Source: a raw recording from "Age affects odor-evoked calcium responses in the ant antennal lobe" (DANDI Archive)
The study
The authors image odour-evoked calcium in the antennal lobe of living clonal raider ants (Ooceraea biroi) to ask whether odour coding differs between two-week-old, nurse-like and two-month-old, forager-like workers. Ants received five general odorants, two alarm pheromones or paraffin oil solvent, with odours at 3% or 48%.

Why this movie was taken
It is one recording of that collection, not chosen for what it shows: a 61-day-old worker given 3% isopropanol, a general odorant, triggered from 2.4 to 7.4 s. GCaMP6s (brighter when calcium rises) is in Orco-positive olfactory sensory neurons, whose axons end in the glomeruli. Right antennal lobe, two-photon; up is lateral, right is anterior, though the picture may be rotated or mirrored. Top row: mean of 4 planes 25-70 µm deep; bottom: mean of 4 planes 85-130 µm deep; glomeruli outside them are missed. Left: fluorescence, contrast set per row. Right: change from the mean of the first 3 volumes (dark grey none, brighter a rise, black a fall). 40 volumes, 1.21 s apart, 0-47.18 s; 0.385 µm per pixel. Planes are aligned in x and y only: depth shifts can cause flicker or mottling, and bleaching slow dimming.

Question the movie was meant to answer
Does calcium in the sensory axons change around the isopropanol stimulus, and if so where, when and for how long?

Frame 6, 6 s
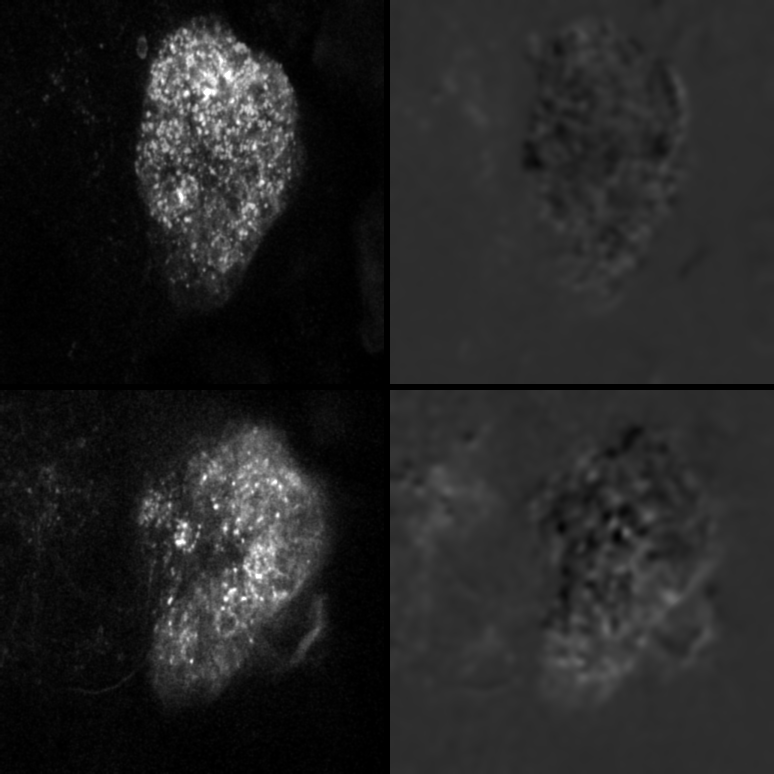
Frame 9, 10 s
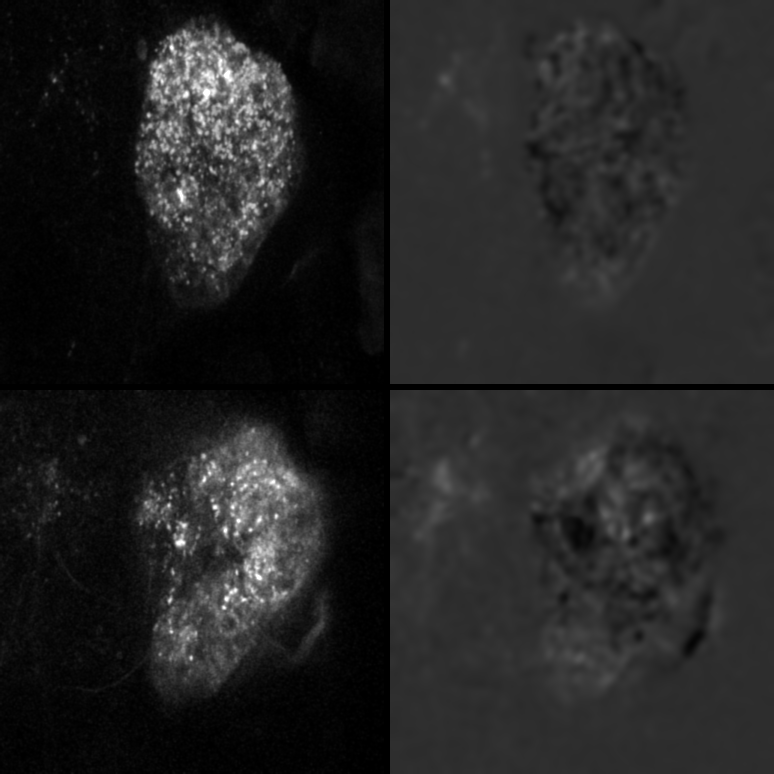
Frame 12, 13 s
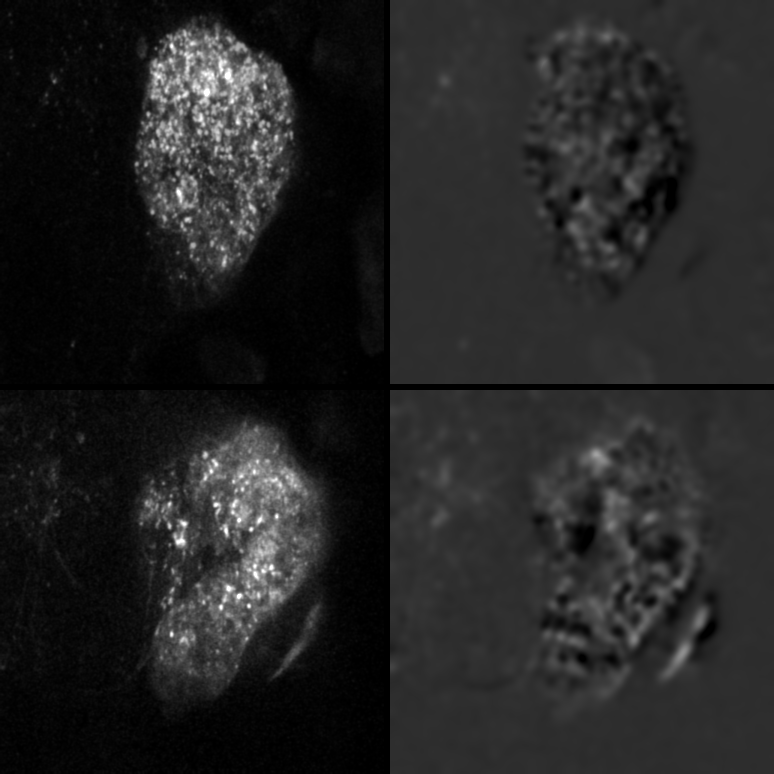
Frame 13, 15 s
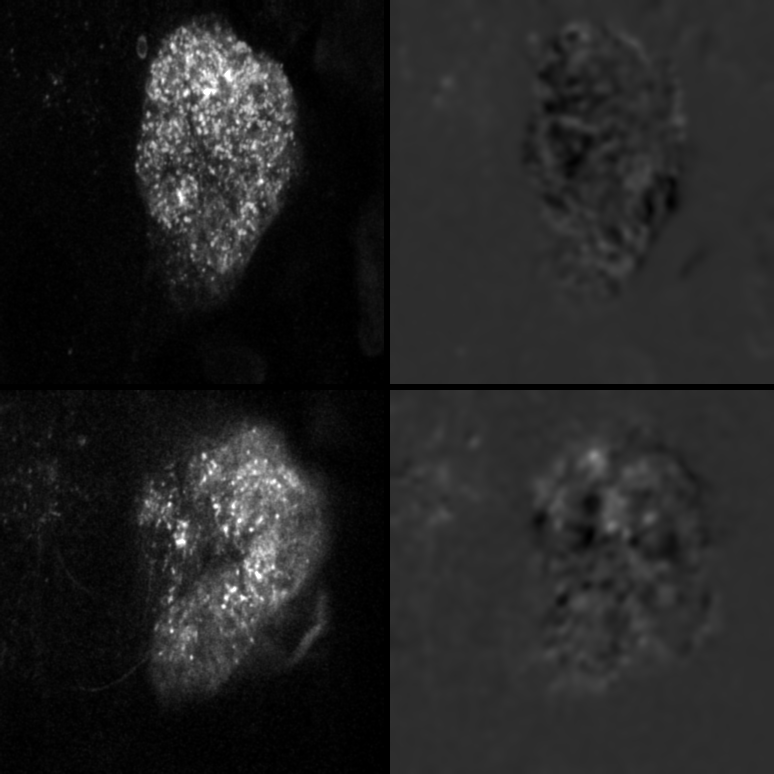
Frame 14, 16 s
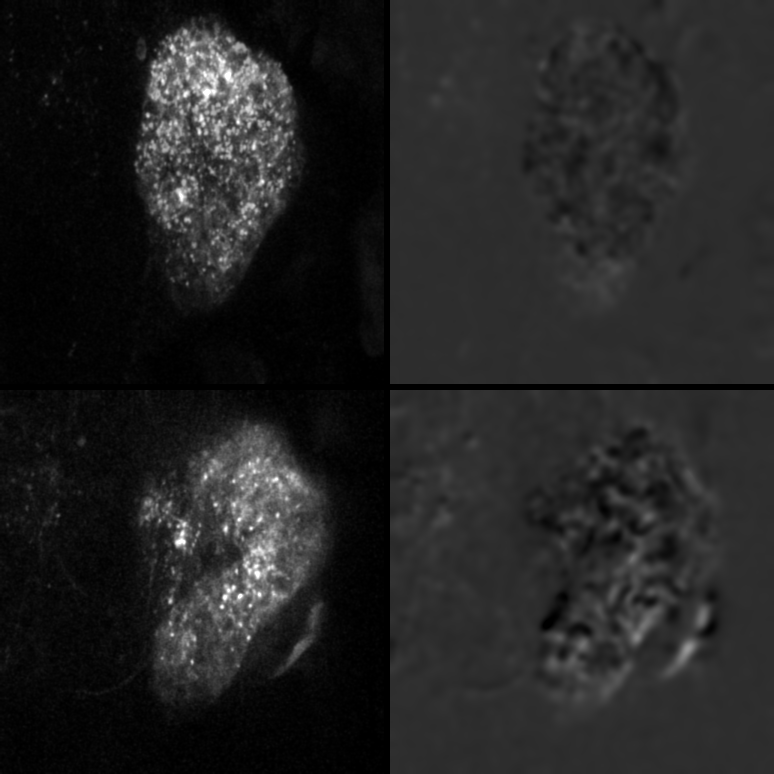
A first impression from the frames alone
Labelled processes outside the sampled glomeruli give the only stimulus-timed rise that decays in place. Seen: the cluster is barely raised at 4 s, clearly raised at 5 s in the deep planes, visible in both depth ranges afterwards, outlasts the odour and fades smoothly to about 20 s, even through the jolts at 13 and 16 s that disturb the lobe. Inference: calcium entry in reporter-carrying neurites outside the sampled glomeruli. They could be sensory axons running beyond the lobe, or cells with unexpected reporter expression. The trigger could be isopropanol, the air puff or the ant's reaction. The notes say a second isopropanol recording of this ant shows the same rise, so a one-off movement is less likely. The background does not predict a response here.

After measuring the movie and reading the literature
Fibres behind ant smell centre brighten after odours
In five of six recordings, from three ants, thin beaded fibres lying behind the smell centre brighten for 10-20 seconds after an odour is triggered, which fits nerve activity in places the study did not measure; a no-odour control was not available, and which cells the fibres belong to is unknown.

Three tests that would settle this could not be run: a solvent movie, a calcium-insensitive channel, and tracing with an Orco stain. What follows is what the six movies show.

Behind the antennal lobe lies a dim field of beads and forked fibres. In the main movie its deep part is unchanged at 2.4 s, 7% up at 3.6 s and 47% up at 4.8 s; the shallow part reaches 65% and holds until 12 s. Both return to baseline between about 20 and 25 s.

The brain moves in depth around onset, so focus was the main worry. Of puncta chosen without reference to the event, 21 rose and 2 fell in the deep planes, and 28 rose and 1 fell in the shallow planes. Lobe appearance, used as a proxy for depth, predicts almost none of the rise. Later jolts bring none. Two findings count against a clean picture. A smooth fibre at the lobe tip also rose 37%, so I withdraw it as a static control. A patch further medial rose 15-21%, so some of the change is a wider faint glow.

The rise repeats in five of six movies, seven of twelve panels and at least three ants. It is clear at both depths only in the two isopropanol movies of one ant. In the sixth movie nothing clear is seen, but there is little label there.

Timing differs with odour. Isopropanol acts at 4.8-6 s in three of three responding movies; ethylpyrazine in the same ant, and propionic acid in another, act at 8.5 s, one trial each. A valve click should act at one time. I infer odour arrival, but without solvent this is not shown.

Which cells these are is untested. The paper says the sensor is specific to olfactory sensory neurons and measures only the lobe. The simplest account is stray reporter in central neurons. A mosquito orco-QF2 line showed stray label from its marker, and this insertion also carries a marker. The rival is sensory axons that run past the lobe; the nearest paper opened, on Anopheles, found Orco-positive axons in the suboesophageal zone. It reports no activity there.

Averaging four planes could make single beads come and go, but it is an unlikely source of a net rise with so few fallers. What is left as new is odour-timed calcium in labelled processes outside the lobe of this ant line, or, if the label is stray, a warning about its specificity. The earlier paper validating the line could not be read.

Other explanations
1. Orco-positive sensory axons past the lobe (about 20%). For: the driver; Orco-positive axons reach the SEZ in two mosquitoes; the smooth fibre at the lobe tip rose 37% in the main movie (about 1.5 SD). Against: no continuity traced; the curved smooth fibre did not rise. I no longer count the smooth fibres as evidence against this rival.
2. Beads entering focus (about 6%). For: the lobe shifts at 3.6-4.8 s in the main movie, and the blob changes with depth. Against: few fallers, decay over more than 10 s, both depth ranges in ant A, no rise with later jolts, depth-proxy prediction of +1.2 or less against 18-21 observed in the main movie.
3. Scattered lobe light (about 2%). For: the posterior-medial patch also rose 15-21%. Against: lobe mean flat, anterior patches flat, sharp beads.
4. Air, valve or the ant's reaction as trigger (about 25%; does not deny calcium). For: no solvent movie, no behaviour channel. Against: odour-dependent latency; stimulus air redirected rather than switched on; baseline flat to paraffin oil by the authors' check, region not stated.
5. Autofluorescence or a pH effect (about 2%). Against: transient brightening in beaded processes.

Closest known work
Nearest opened: PMC5063964 (Anopheles Orco-QF2), passages read: Orco-positive axons innervate the SEZ as well as the antennal lobe; the authors call it the first insect case outside the lobe. Same: Orco-QF2 label beyond the lobe. Differs: static anatomy, axons from the labella, mosquito.
PMC11917485 (Aedes orco-QF2), opened, passages read: stray central-brain label from the 3xP3 marker, gone once the marker is removed; Orco-positive axons to the SEZ. Differs: other marker, some label putatively glial, no odour response there.
PMC11265976, opened: the same recordings, lobe only.
PMC9142144 (Drosophila lateral horn odour responses), abstract only, not opened: odour responses in central neurons are ordinary.
PMC13733831 (ant preprint), opened, only 2,027 characters available, no match.
Left as new: odour-timed calcium in labelled processes outside the antennal lobe in this ant line. If the label is off-target, only the warning about specificity is new.

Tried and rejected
Smooth fibres and blobs as a focus control: partly failed. The lobe-tip fibre rose 37%, the curved fibre and the blob fell 18% and 9%.
Panels that did not pass alone: A ethylpyrazine deep (puncta 8 against late maximum 9; z 3.5), B deep (z 2.7), D shallow, both C panels.
Lobe glomeruli as a latency reference: too mixed with depth flicker; one ethylpyrazine glomerulus half-rises at 12.1 s, after the fibres, but one spot settles nothing.
Projection and averaging: the movie averages 4 planes 15 µm apart, smooths by 0.8 px and aligns in x and y only. A bead drifting in depth between planes could change brightness, so averaging could make single beads appear. It is an unlikely source of a net rise with few fallers in 7 of 12 panels. Dim pixels are only a few grey levels above black, so percentages are approximate. Excerpting is not an issue: all 40 volumes are present.
Ant D's early baseline is disturbed by jolts, so frames 5-7 were used there in a check.
Soma tracing: not possible with these averages.

